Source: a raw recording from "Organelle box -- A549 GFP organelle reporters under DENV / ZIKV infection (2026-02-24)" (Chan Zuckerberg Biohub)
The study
Live A549 human lung adenocarcinoma cells, each well carrying one GFP-tagged organelle marker, were imaged in 3D every 6 hours on a spinning-disk confocal in two uninfected wells, one Dengue-virus well and one Zika-virus well. The collection allows organelles to be compared with and without infection.

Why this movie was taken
It is one of 17 uninfected control fields with this marker (wells A5 and B5); this one is from well B5. Left panel: GFP-tagged RAB11A, a marker for recycling endosomes, in grey. Right panel: label-free phase of the same field, one plane, reconstructed from brightfield. There are four frames, at 0, 6, 12 and 18 h after the first frame; 0.352 µm per pixel. GFP is a maximum projection that may not span the cells' whole depth, reduced in size and shown with gamma 0.7 and fixed contrast; the brightest parts can saturate. Bleaching, drift and focus were not corrected. Cells can move, divide or detach unseen between frames. The predicted nucleus and membrane channels are not shown. Fields of one well may overlap and are not independent replicates.

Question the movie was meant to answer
How do the RAB11A signal, cell shape and cell coverage look over 18 h without added virus, as a baseline for the infected wells?

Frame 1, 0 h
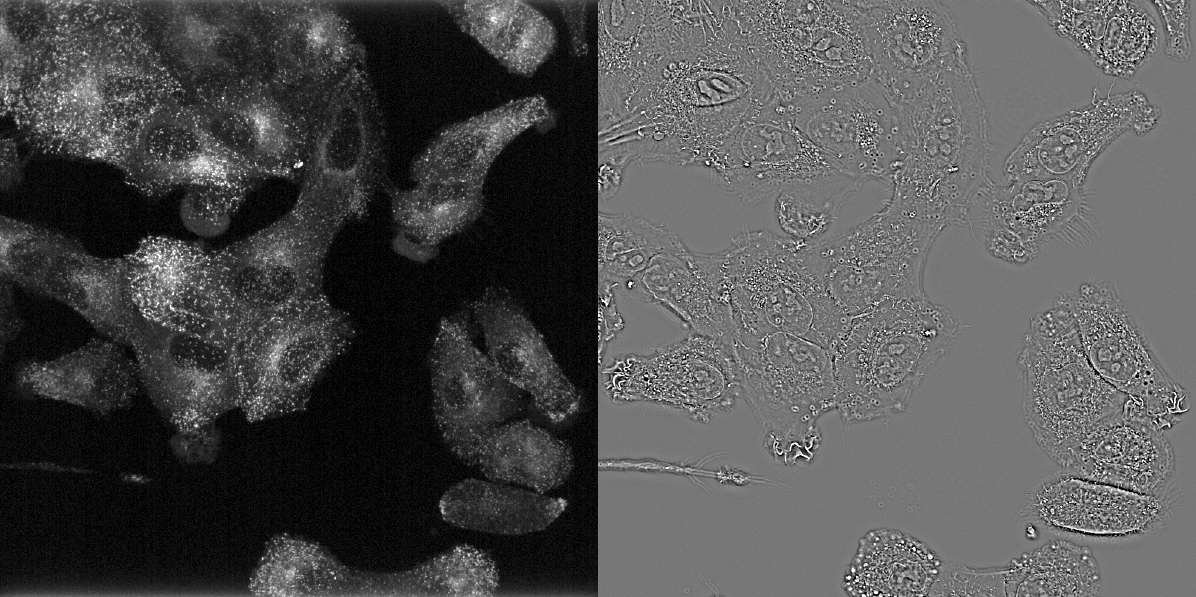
A549 cells, a lung adenocarcinoma line with epithelial character, continually internalise membrane and receptors and return much of that cargo to the surface. RAB11A is the small GTPase that directs the slower recycling route. In its GTP-bound form it sits on recycling endosomes and recruits effectors that link them to motors and exocytic tethers; in its GDP-bound form it can be held in the cytosol. In many cells these endosomes gather near the centrosome and send carriers outward. Viruses can remodel or exploit such traffic, so this virus-free field sets the baseline for the Dengue and Zika wells.

The culture is subconfluent, with a cohesive island, smaller groups and open substrate. Most cells are flat, with clear nuclei and nucleoli. RAB11A marks many scattered puncta, often denser beside the nucleus, probably the pericentrosomal recycling compartment, while nuclei are comparatively dark. Some cells show mostly diffuse signal, suggesting differing expression or membrane-bound fraction. Lobed protrusions carry haze but few puncta, so cytosolic protein probably fills them while endosomes are largely excluded. Ruffled edges and fine fibres suggest active protrusion and retraction. One compact, thick-edged cell with puncta at both ends may be rounding for division or retracting; a single frame cannot decide.

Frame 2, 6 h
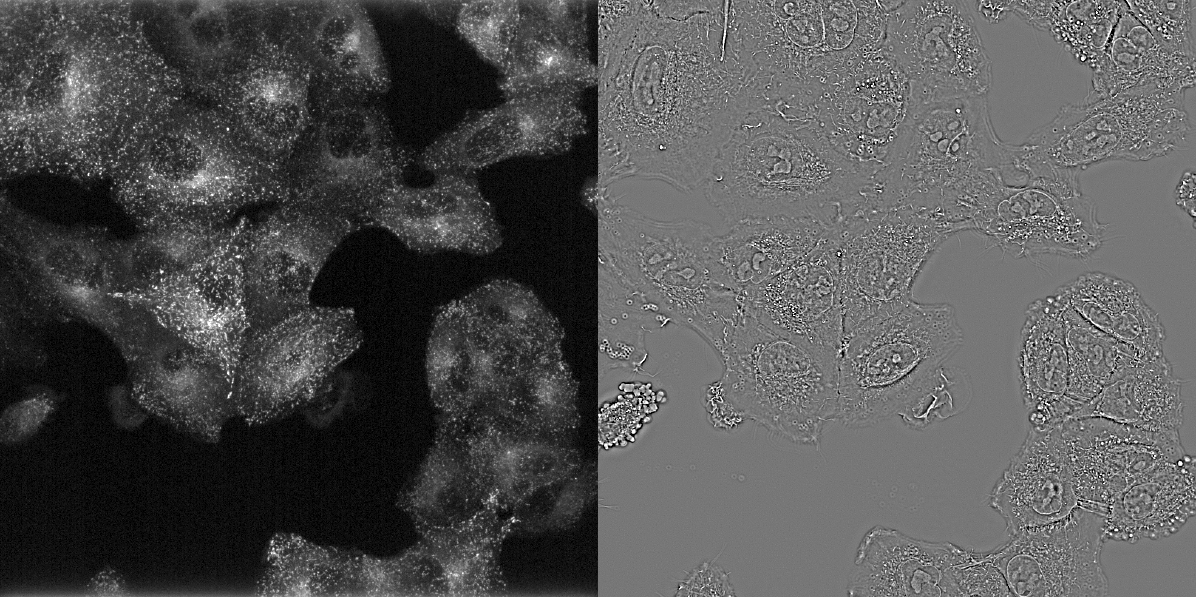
The cells are spreading and joining neighbours, raising cover from about 53% to 64% of the field. The cleft inside the island has narrowed, the formerly separate pair beside it now connects to its margin, and the neighbouring colony has fused with the pair of cells below it. Lamellipodial crawling and cell-cell adhesion probably drive this, but crawling itself is not resolved at 6 h spacing. The compact, thick-edged cell is gone and its group contains more flat cells; division with respreading would fit, as would migration into the group.

RAB11A still marks dispersed puncta with a denser zone beside many nuclei, so the recycling compartment persists as cells change shape. The most brightly labelled cell in the island, probably the rounded-lobed one from 0 h, is now angular, with one nucleus and puncta lining narrow processes between neighbours. Its endosomes may be aligned along microtubules there, either in extensions or in retracting tails. At the island's lower edge, ruffled lobes again hold haze but few puncta. A separate cell at the edge of the field is heavily blebbed, suggesting contraction or early death, without any added virus.

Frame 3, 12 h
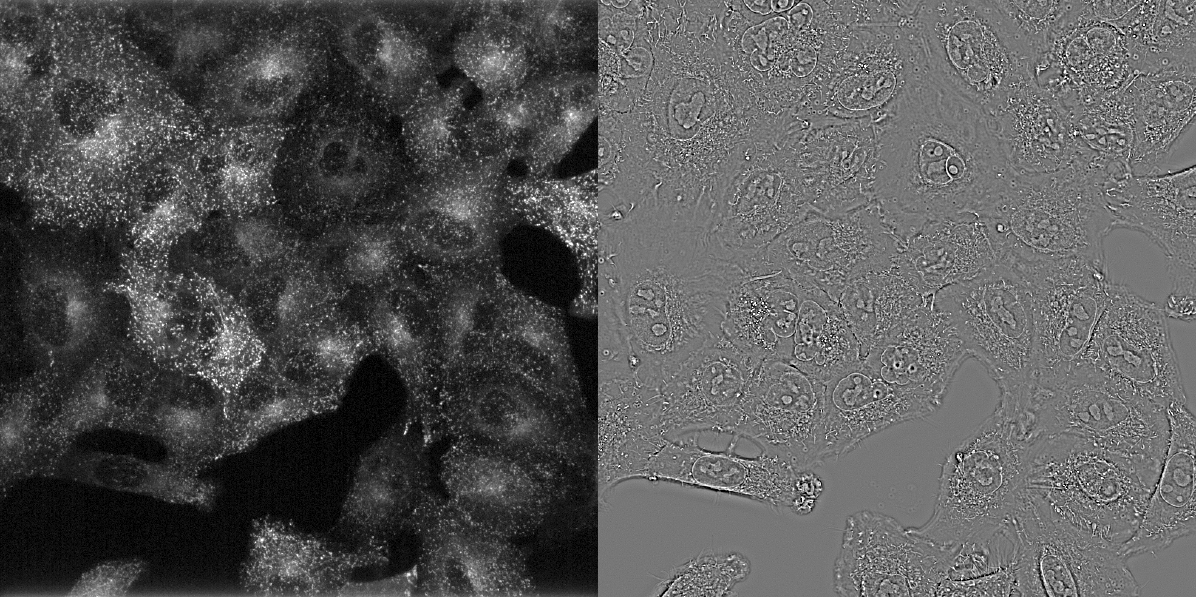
The cells have closed most of the open substrate between the main island and its neighbouring colony, joining all groups into one connected sheet that covers about 83% of the field. It is not yet closed: a deep notch of roughly 4,600 µm² and several smaller gaps remain. Spreading and collective crawling probably did most of this; a brightly labelled cell now reaching in from outside the field shows immigration contributes, and division may too, though no mitosis is caught. Some remaining gaps have smooth, concave borders, suggesting contractile actin under tension between adhesion sites.

RAB11A remains punctate, and many cells keep a dense juxtanuclear zone, so increased contact has not visibly dispersed the recycling compartment. Differences between cells persist: a large flat cell, probably the dim one at the island's margin since 0 h, carries few, dim puncta. The round body at its nucleus excludes RAB11A and holds a nucleolus-like spot, favouring a nuclear lobe or micronucleus over a vacuole. The bright island patch is broader and now overlies two nuclei, so the cell may have divided; it keeps at least two narrow, puncta-lined processes. The blebbed cell is no longer identifiable, so its fate stays open.

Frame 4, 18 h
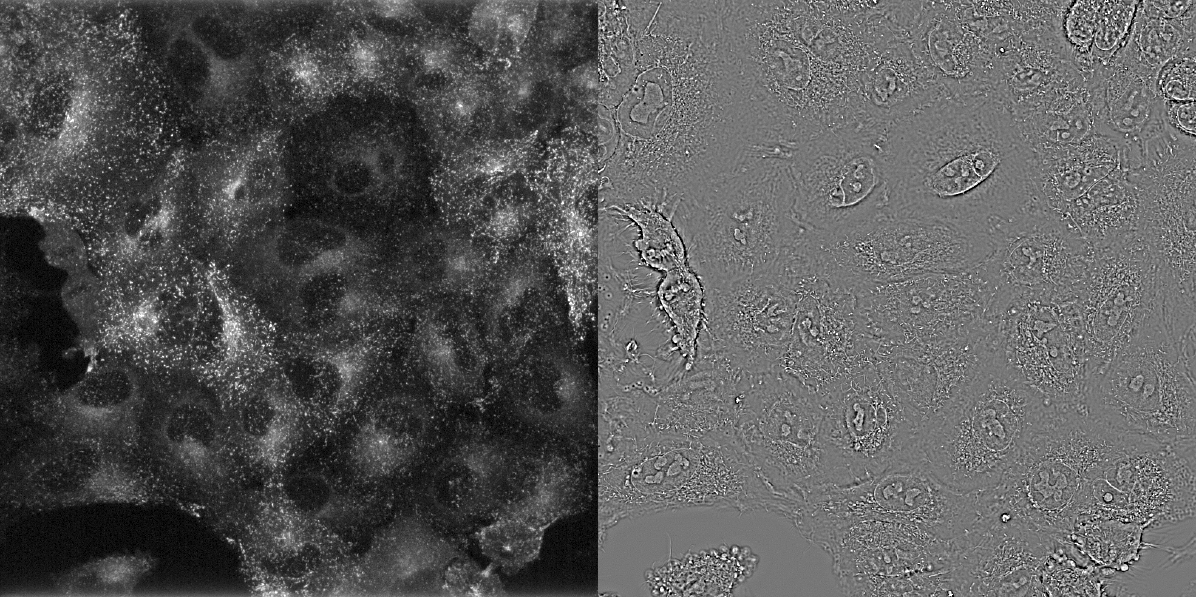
The cells complete most of the sheet, now about 93% of the field: the upper part of the deep notch and the gap near its far margin have filled with flat, touching cells, probably by spreading and crawling, with division possible. About 1,700 µm² of the notch stays open, and the cell within it is now heavily blebbed. At another margin, where only a dim strip lay before, open space has roughly doubled to about 800 µm². Two narrow, thick-edged cells joined end to end, with spiky fibres, now stand where a large flat cell lay; retraction from lost adhesion, early death or a recent division could each produce this. Their RAB11A is mostly diffuse with few puncta and no clear juxtanuclear zone. Several compact cells have appeared elsewhere, including a closely apposed pair that could be daughters, though no mitosis is seen.

RAB11A keeps its dispersed puncta and juxtanuclear zones in most cells at near confluence. In one central cell, faint strands fan out from that zone, as expected if carriers follow microtubules. What is probably the same large flat cell remains dim, favouring stable low expression. The brightest patch still overlies two nuclei but has lost its narrow side and lower processes, favouring transient extensions or tails. The uninfected baseline therefore includes gap closure, retraction, blebbing and uneven labelling.

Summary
RAB11A recycling endosomes return internalised membrane and receptors to the cell surface, and as known from other cells, they travel along microtubules and often gather near the centrosome. At 0 h this subconfluent A549 culture held an island and smaller groups, with RAB11A in scattered puncta, often denser beside nuclei. By 6 h the cells had narrowed the island's cleft, joined a nearby pair to its margin and fused the neighbouring colony with another pair. By 12 h all groups formed one connected sheet, still with a deep notch, and by 18 h this covered most of the field. Spreading, crawling and adhesion probably drove closure, with some immigration and possibly division adding cells; no mitosis was caught. The culture also lost ground locally: a blebbed cell at 6 h could not be followed, another cell was blebbed at 18 h, and two narrow cells then lay beside widened open space. Throughout, many cells kept puncta and a juxtanuclear zone, so the recycling compartment probably re-forms or persists as cells change shape and gain contacts.

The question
The movie answers this partly. All four frames show RAB11A remaining punctate, with juxtanuclear enrichment in many cells and marked differences between cells. Cells range from elongated or lobed at 0 h to mostly broad, flat neighbours at 12 and 18 h. Coverage rises from about 53% to 64%, 83% and 93%, although gaps remain; two other uninfected fields, one from each well, rise similarly, from 47-52% to 94-95%. Blebbing at 6 and 18 h and narrow, thick-edged cells at 18 h show that such shapes arise without added virus. A few fields cannot define the normal range, and uncorrected focus, bleaching and projection depth prevent firm intensity trends. Infected wells should be compared at matched density.

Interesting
1. Endosome-poor lobes. At 0 and 6 h, ruffled lobes at the island's edge contain diffuse RAB11A but few puncta. Dense actin may exclude endosomes, or the lobes may be blebs lacking microtubules. The pattern is fairly clear, the cause uncertain. Image actin, microtubules and RAB11A every few seconds, then perturb each filament system.

2. A dim, large cell. Probably the same cell in all four frames has few, weak puncta, and from 6 h a round body that excludes RAB11A lies at its nucleus. At 12 h the body holds a nucleolus-like spot, favouring a nuclear lobe or micronucleus; the cell may be a low expresser, and polyploidy is possible. Identity is moderately sure, cause unknown. Track it at short intervals, with DNA and membrane dyes and antibody to total RAB11A.

3. Puncta in narrow processes. At 6 h the brightest island cell has puncta lining thin processes; at least two remain at 12 h, when the bright patch overlies two nuclei, and they are no longer evident at 18 h. They could supply membrane to extensions or be caught in retracting tails. The alignment is clear, the function a guess. Use rapid imaging with labelled microtubules and transferrin-recycling assays.

